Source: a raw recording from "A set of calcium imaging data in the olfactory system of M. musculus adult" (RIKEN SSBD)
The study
In vivo two-photon GCaMP imaging of the adult mouse olfactory system (sensory neuron cell bodies, their axon terminals in glomeruli, and mitral/tufted cells), comparing activity during nasal airflow and during odors at several dilutions.

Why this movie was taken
It is one of many recordings in that comparison, not chosen for what it shows. A tracheotomized living mouse expresses GCaMP3 (brighter when calcium rises) in mitral/tufted cells; the structures are inferred to be dendrites in glomeruli. Valeraldehyde 1:100 (inferred from the label 'Var100') is given for 12 s, with onset inferred at about 55 s; no stimulus or breathing trace exists. Artificial sniffing is inferred, one cycle per 0.6 s. Both panels show the same 489 x 24 µm strip (0.66 µm per pixel, enlarged 3x). Top: fluorescence in gray, fixed contrast. Bottom: dF/F against the mean of 48-53 s, blurred by 4 µm: black no change, red +30%, yellow +80%, white +150% or more, blue -25%, cyan -50%. The 255 frames, each the mean of 3 scans, are 0.110 s apart and cover 48.0-75.9 s of an 81 s recording. Motion, bleaching and detector offset are not corrected.

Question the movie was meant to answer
Does calcium signal along the strip change around odor exposure, and if so where, when and in which direction?

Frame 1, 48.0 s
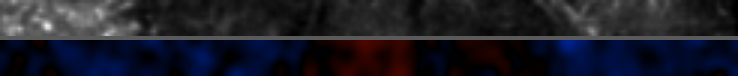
The strip crosses the glomerular layer of the olfactory bulb, where mitral and tufted cells probably spread their apical dendritic tufts. In the mouse, each glomerulus collects axons from sensory neurons expressing one odorant receptor. Their glutamate excites the tufts, while periglomerular and other local interneurons inhibit them and limit sensory input, so an odor can raise activity in one glomerulus and lower it in its neighbour. GCaMP3 follows the resulting dendritic calcium with a lag of tenths of a second. Because tracheotomy separates breathing from nasal airflow, artificial sniffs can drive the nose at a set pace; airflow alone is known to excite some sensory neurons mechanically. The experiment will test how valeraldehyde changes activity on top of that background.

The system is now before the inferred odor onset, in its resting, possibly airflow-driven state. Dense, bright dendrites fill one end, finer processes converge near the other, and dimmer neuropil lies between. Calcium signal is modestly above its baseline mean in a central patch about 55 µm wide, the size of a single glomerulus and bordered by darker gaps, while much of the flanking tissue is slightly below. This could be ongoing, sniff-linked activity in one glomerulus, but a single frame cannot separate that from noise or slight tissue motion.

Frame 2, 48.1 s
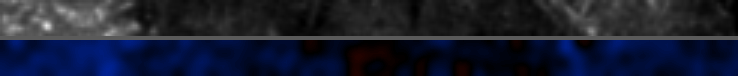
The mitral/tufted dendrites show slightly less calcium signal than 0.1 s earlier along nearly the whole strip, still well before the inferred odor onset. The dense tufts at the bright end slip further below their baseline mean, and the central patch, probably one glomerulus, loses most of its small excess but remains the highest region. A shared decline would fit many glomeruli relaxing together between artificial sniffs, since common airflow would drive them in step and GCaMP3 can fall partway in this time. It fits equally well with noise, or with slight brain movement along the depth axis, because the dendrites keep their sideways positions. One step cannot tell these apart; a rise and fall repeating every 0.6 s or so would favor sniff-driven activity, although heartbeat and breathing movements can also be rhythmic.

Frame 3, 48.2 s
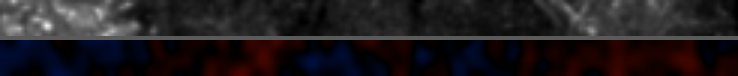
Calcium signal recovers across most of the mitral/tufted dendrites, still well before the inferred odor onset, so this is fluctuation in the resting or airflow-driven state. The dense tufts at the bright end climb back toward their baseline mean. The dim neuropil beside them and the glomerular region around the converging processes rise slightly above theirs. The central patch does not share the rise: its small excess is largely gone, and the tissue on both sides of it sits a little below baseline. Either its activity at 48.0 s was a passing fluctuation, or its dendrites follow a different time course from their neighbours.

A dip and rebound within about 0.2 s could be part of a sniff cycle, with glomeruli differing in timing or in airflow sensitivity. Steps of 7–9% averaged over whole regions are several times the frame-to-frame noise of 1–2%, so noise is unlikely, but small movement in depth remains possible. They show how much the signal varies without odor, which a real response must exceed.

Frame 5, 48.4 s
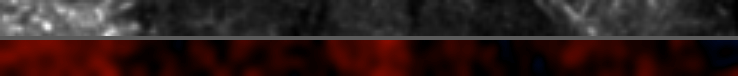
Calcium signal rises together across nearly all the mitral/tufted dendrites, still before the inferred odor onset, and then the regions diverge. Within one 0.1 s step the dense tufts go from slightly below their baseline mean to about 10% above it, and the glomerular region around the converging processes rises too. By 48.4 s the tufts remain raised and that region has partly fallen back, while the central patch has climbed further, also to about 10%, and stands out between its dark gaps.

The patch has regained the outline it had at 48.0 s and crests later than its neighbours: this may be one glomerulus whose dendrites fluctuate as a unit. Shared airflow could excite several glomeruli in one sniff, with differing input and local inhibition shaping when and how long each is active. The abrupt, strip-wide onset also fits movement in depth, although the later regional differences are less easily explained by a uniform shift. No sniff rhythm is established yet.

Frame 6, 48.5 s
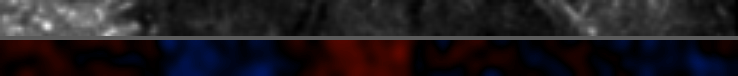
The central patch keeps its raised calcium signal while most other mitral/tufted dendrites lose theirs, still before the inferred odor onset. The dense tufts fall back close to their baseline mean, the dim neuropil between them and the patch drops slightly below its own, and the region around the converging processes returns to a mix of slightly high and low. The patch's excess ends sharply at the dark gap on its far side, as expected if dendrites sharing one glomerulus, and so one set of receptor axons, are excited together.

The central glomerulus is thus about one frame behind the others. Such a lag could arise if a shared airflow pulse drives its receptor axons later, or if calcium lingers longer in its dendrites; a uniform shift in depth would move all regions at once. Its highs at 48.0 and 48.4–48.5 s are roughly a sniff apart, but two highs do not establish a rhythm. The neighbouring dip could be the trough of the same cycle or reflect local inhibition, and movement may contribute.

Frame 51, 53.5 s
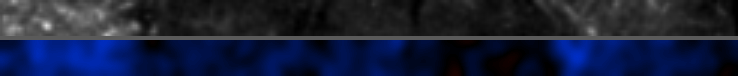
Still before the inferred odor onset, the mitral/tufted dendrites show no sustained rise in calcium but swing regularly, completing about eight cycles since 48.5 s at one per 0.60 s, the inferred sniff period. The dense tufts swing most, about 16% from trough to crest; the present low is one trough. Such regularity rules out noise as the main cause and fits airflow-driven input; mechanosensitive receptor neurons are thought to be the main source of breathing-locked bulb activity [PMC8007577].

The regions are not in step. The neuropil and the region around the converging processes crest first, the tufts about 0.04 s later and the central glomerulus about 0.1 s after the neuropil. The dendrites show no matching sideways motion, and uniform movement in depth would not readily produce these delays, although some movement cannot be excluded.

The central glomerulus's high at 48.5 s was therefore a crest of this cycle, on a mean that has since slipped from about 3% above baseline to 4% below it. Its ongoing drive may wander slowly, or focus may. An odor response must outlast or exceed these swings.

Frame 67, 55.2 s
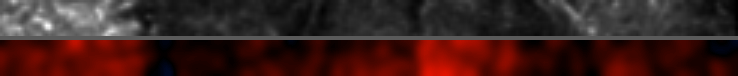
The mitral/tufted dendrites may be starting to respond to valeraldehyde, just after the inferred onset at about 55 s. In the preceding half second, calcium signal made another modest swing: it rose first in the neuropil beside the dense tufts and around the converging processes, then returned near baseline by 55.1 s. Within the next 0.1 s it jumps to about 20% above baseline, locally 25%, in a region roughly 65 µm wide, sharply bounded by the dark gap that separates it from the earlier central patch. The dense tufts gain about 13% and the central patch about 9%, within the size of their earlier swings; other neuropil rises only weakly.

A glomerulus-sized domain with a sharp edge suggests that receptor axons sensitive to this odor are releasing glutamate onto its dendrites. The weaker, widespread rise could be another airflow-linked swing, movement in depth, or broader odor input. The domain took little part in the preceding swing, which favors new local drive, but one frame cannot show whether it will last.

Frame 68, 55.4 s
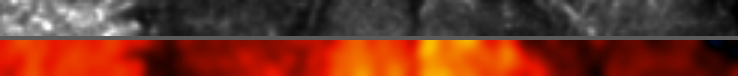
The mitral/tufted dendrites are now responding strongly, and the response has spread to several glomerulus-sized regions within about 0.1 s. The domain that led at 55.2 s climbs to about 50% above baseline, locally 60%. The central patch, barely raised before, jumps to about 45%, and the dense tufts reach about 35%. The neuropil beside the tufts and the region around the converging processes gain less, about 20% and 12%, and the gap bordering the tufts stays closer to baseline.

These rises exceed the earlier swings and follow glomerular boundaries while the dendrites hold their positions, so movement alone is now an unlikely explanation. Valeraldehyde probably activates several receptor types at this high concentration, with the leading domain receiving stronger or slightly earlier input; excitatory relay through external tufted cells could add to it. The weak rise in the neuropil may include out-of-focus light. Whether inhibition or the sniff cycle will shape the response cannot yet be judged.

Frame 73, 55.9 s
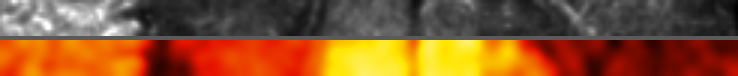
The mitral/tufted dendrites reach a first peak of their odor response, relax partly, then are driven up again. By 55.6 s the central patch has caught up with the domain that led, both at about 80–90% above baseline, so the later start did not mean a weaker response. The dense tufts reach about 50%. The neuropil beside them climbs to about 40%, so it takes a larger part than my last note suggested. All four sag by 55.8 s, the two strongest to about 60–75%, and rebound within 0.1 s.

The second rise begins about 0.6 s after the first, as expected if each artificial sniff delivers a pulse of odor, with calcium and GCaMP3 decaying too slowly to return to baseline between pulses. Movement in depth may add to the shared dip. The region around the converging processes stays weak, with one spot briefly below baseline, so the response is selective. That dip is too small and brief to establish inhibition.

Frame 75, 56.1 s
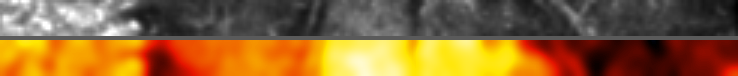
The mitral/tufted dendrites climb past their first peak, as the second drive builds on calcium left from the first. Most of the gain comes by 56.0 s. Then the central patch holds at about 110–130% above baseline in its core, overtaking the domain that led, which levels off near 90–100%. The dense tufts reach about 60–65% and the neuropil beside them about 50–55%, also beyond their earlier peaks.

Successive odor pulses probably arrive faster than calcium and GCaMP3 can decay, so the signals summate. The central glomerulus may gain more because its input keeps growing or because inhibition restrains its neighbour more; one cycle cannot distinguish these.

The region around the converging processes takes little part: it gains slightly at most, then slips, with small spots near baseline. This contrast shows the second rise is also selective, and argues against strip-wide movement as its main cause. Weak input or local inhibition could keep that region low, but no sustained fall below baseline supports inhibition yet.

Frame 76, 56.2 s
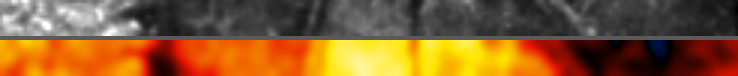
The mitral/tufted dendrites pass the crest of the second odor-driven rise and begin to fall together. Within 0.1 s the central glomerulus drops from about 115% to 100% above baseline and the domain that led from about 90% to 77%; the dense tufts lose about 9 percentage points and the adjoining neuropil about 5. The central glomerulus stays highest and fairly even across its width, so its dendrites probably share strong input as a unit. A shared decline is expected if glutamate release pauses between sniffs, leaving calcium to clear and GCaMP3 to release it; the domain's larger proportional loss may reflect weaker or briefer input.

Around and beyond the converging processes, signal slips toward baseline, and one small spot dips roughly 10% below it. The processes keep their sideways positions, but movement in depth could still contribute. Local interneurons excited by the active glomeruli might be suppressing dendrites here; equally, ongoing airflow input may simply be ebbing. The dip remains within the size of the pre-odor swings, so inhibition would need it to deepen or last.

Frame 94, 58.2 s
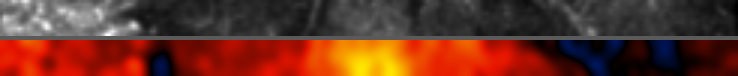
The mitral/tufted dendrites remain in their odor response about 3 s after the inferred onset, but its strength is now sorting by region. At comparable crests the central glomerulus falls only from about 115% to 100% above baseline and the dense tufts from about 62% to 56%, whereas the domain that led falls from about 90% to 63% and the neuropil beside the tufts from about 52% to 40%. Receptor adaptation, transmitter depression at axon terminals, or local inhibition could weaken some inputs more than others.

Within the latest cycle, the central glomerulus makes most of its rise in about 0.1 s and then declines over about 0.3 s, fitting brief sniff-driven input followed by slower calcium and GCaMP3 decay. The present low is thus a trough, not the response ending.

Around the converging processes, troughs dip more broadly than early in the response, locally about 10% below baseline, but signal recovers at each crest. These dips are no deeper than the pre-odor troughs there, and the sniff-averaged signal is still about 5% above baseline, so nothing yet shows inhibition.

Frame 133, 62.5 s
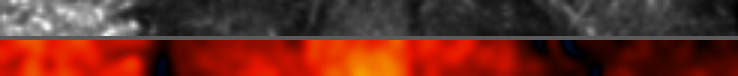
The mitral/tufted dendrites are still being driven about 7.5 s after the inferred odor onset, but the response is weakening in every region. At comparable crests since 57.9 s, the central glomerulus has fallen from about 100% to 75% above baseline, so it now shares the decline seen earlier in the domain that led, itself down from about 63% to 43%. The dense tufts fall from about 56% to 47% and the neuropil from about 40% to 33%. Receptor adaptation is a likely cause: in mice, glomerular habituation after long odor exposure arose mainly in the nose rather than at the axon terminals [PMC4585128]. Growing local inhibition could add to it. Bleaching is a poor explanation, because crests around the converging processes have not declined.

The present moment is early in a new rise: the tufts, adjoining neuropil and region around the converging processes recover while the central glomerulus has not yet turned upward. This repeats the order of the pre-odor cycles, so its input probably arrives later within each sniff. The region around the processes still alternates between small dips and slight excesses without deepening, which argues against strong sustained inhibition there.

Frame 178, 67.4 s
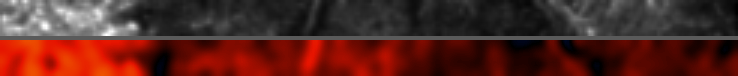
The two main odor-responsive regions appear to be losing their drive, about 12 s after the inferred onset, when valeraldehyde should end. At its last crest, near 66.9 s, the central glomerulus still reached about 62% above baseline, having declined more slowly than before. It then falls step by step to about 18% in half a second, and the domain that led drops from about 37% to 8%. Neither rises again when the next upswing begins elsewhere, unlike in earlier cycles. Receptor axons have probably stopped releasing odor-evoked glutamate, leaving dendrites to clear calcium.

The dense tufts instead fall to about 6%, then rebound to about 32%, with smaller rises in adjoining neuropil and around the converging processes. The rebound comes on the sniff schedule, so airflow or remaining odor probably still drives these regions, although depth movement may add to it. The tufts' deep trough corrects my earlier suggestion that slow decay holds all responding regions up between pulses. Around the processes, a broad dip of roughly 5%, locally 10–15%, reverses within 0.1 s, so sustained inhibition remains unsupported.

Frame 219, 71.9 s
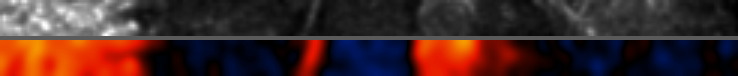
The mitral/tufted dendrites have entered a new state about 5 s after the inferred odor end, in which some regions are driven and another is suppressed. The central glomerulus, once the strongest responder, reached baseline by 67.9 s and kept falling; since about 68.5 s its sniff-averaged signal has stayed 8–10% below baseline, and it follows the sniff only weakly. Its ongoing airflow-driven glutamate input may be reduced by receptor adaptation or inhibition of release; in other mice, suppressed mitral/tufted calcium nearly always accompanied reduced glutamate input [PMC8059884].

Across the gap, the domain that led first fell to baseline, then regained drive sniff by sniff, with crests in a rounded part about 40 µm wide growing from about 23% at 68.2 s to 51% by 71.2 s. The rest reaches only about 25%, so the domain may not be one glomerulus. The dense tufts dipped to 8% at 67.9 s and now crest at about 55%, above their late-odor crests near 40% but below their first odor peaks. Their swing of nearly 30% exceeds the 16% before odor, so each sniff now has a larger effect. A rebound after inhibition, enhanced airflow input or residual odor could cause this. Dendrites have shifted sideways by about 1 µm at most, but slow focus drift could contribute.

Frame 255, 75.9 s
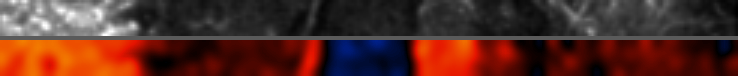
The mitral/tufted dendrites hold their mixed post-odor state to the end of the movie, about 9 s after the inferred odor end. The central glomerulus stays roughly 4–11% below baseline throughout the last sniff-length cycle, with an upswing of only a few percent. Its airflow-driven input may therefore be adapted or inhibited. The dense tufts swing from about 47% above baseline to 19% and back to 43%, and the rounded, 40 µm part of the former lead domain from about 38% to 14% and back. Both still appear to receive rhythmic drive, while the neuropil and the region around the converging processes swing near baseline.

Crests in the tufts and rounded part have slipped by about a fifth since 71.9 s, so the drive is fading slowly and could be a long-lasting aftereffect of odor. A thin process bordering the central glomerulus stays raised too, swinging between about 18% and 30% with the sniff. It may carry calcium of its own, but a sideways shift of about half a micrometre there could also expose more of it. The odor excited several glomeruli selectively; what followed remains unresolved between altered activity and drift within this recording.

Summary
Mitral and tufted cells probably spread dendritic tufts through the glomeruli crossed by this strip. Receptor axons excite the tufts with glutamate, local interneurons restrain them, and GCaMP3 reports the resulting calcium with a lag. Before odor (48.0–55.1 s), calcium swung regularly every 0.60 s, by about 16% in the dense tufts, with the central glomerulus cresting about 0.1 s after the neuropil. This fits airflow-driven input at each artificial sniff.

From 55.2 s one domain rose first, and by 55.4 s the central glomerulus and dense tufts had joined. Successive sniffs summated, taking the central glomerulus to about 115% above baseline by 56.1 s. Responses then weakened in every strongly responding region, rippling with each sniff, until about 67 s. Receptor adaptation is likely [PMC4585128]; weaker release or inhibition could add.

Near 67.4 s the central glomerulus and lead domain fell within about half a second. From about 68.5 s the central glomerulus lay 8–10% below baseline, whereas sniff-linked swings rebuilt in the dense tufts (crests near 55%) and a rounded part of the lead domain (near 50%), fading slowly by 75.9 s.

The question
Yes. Calcium rises around the inferred odor period, beginning at 55.2–55.4 s: most in the central glomerulus and the domain across the gap, moderately in the dense tufts and adjoining neuropil, weakly around the converging processes. After odor it falls below baseline only in the central glomerulus; dips around the processes during odor are no deeper than those before it.

Three other trials of the same odor and tissue show the same rise, the same regional order and the same post-odor mixture. In all four, the central response reaches half its first peak 0.37 s after a pre-odor tuft crest, although its clock time varies by about 0.5 s. The pre-odor rhythm and odor arrival therefore share one cycle, as expected if both follow the sniff rather than heartbeat. Tissue returns close to its starting appearance at the start of the other trial compared, so random drift does not explain the post-odor state; odor-locked movement or blood-volume change still might. Without stimulus records or air-only controls, cause and exact latency remain inferred.

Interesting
1. After odor, neighbouring regions diverge: the central glomerulus sits below baseline while each sniff drives the tufts and rounded domain harder than before odor. Odor may leave lasting loss of input in one and enhanced or residual drive in others. I am confident of the signal difference, since it repeats in four trials, and moderately confident it is neural. Air-only controls, glutamate imaging, a calcium-insensitive reference fluorophore and depth tracking would test it.

2. The rounded part of the lead domain reached half its first peak about 0.04 s before the central glomerulus (0.03–0.04 s in all four trials), yet declined sooner. The central glomerulus also lags within the pre-odor sniff cycle, so its input may simply arrive later in each sniff. The lead is shorter than one frame, so its exact size is uncertain. Faster imaging across dilutions, paired with receptor-axon imaging, could separate input timing from inhibition.

3. Only a rounded part of the lead domain, about 40 µm wide, stays strongly raised after odor; the rest reaches about half as much. The domain may contain two glomeruli or dendrites of different cell types. Confidence is moderate, since a repeatable focus change could mimic it. Volume imaging, receptor-axon labelling and sparse dendrite labelling would help.

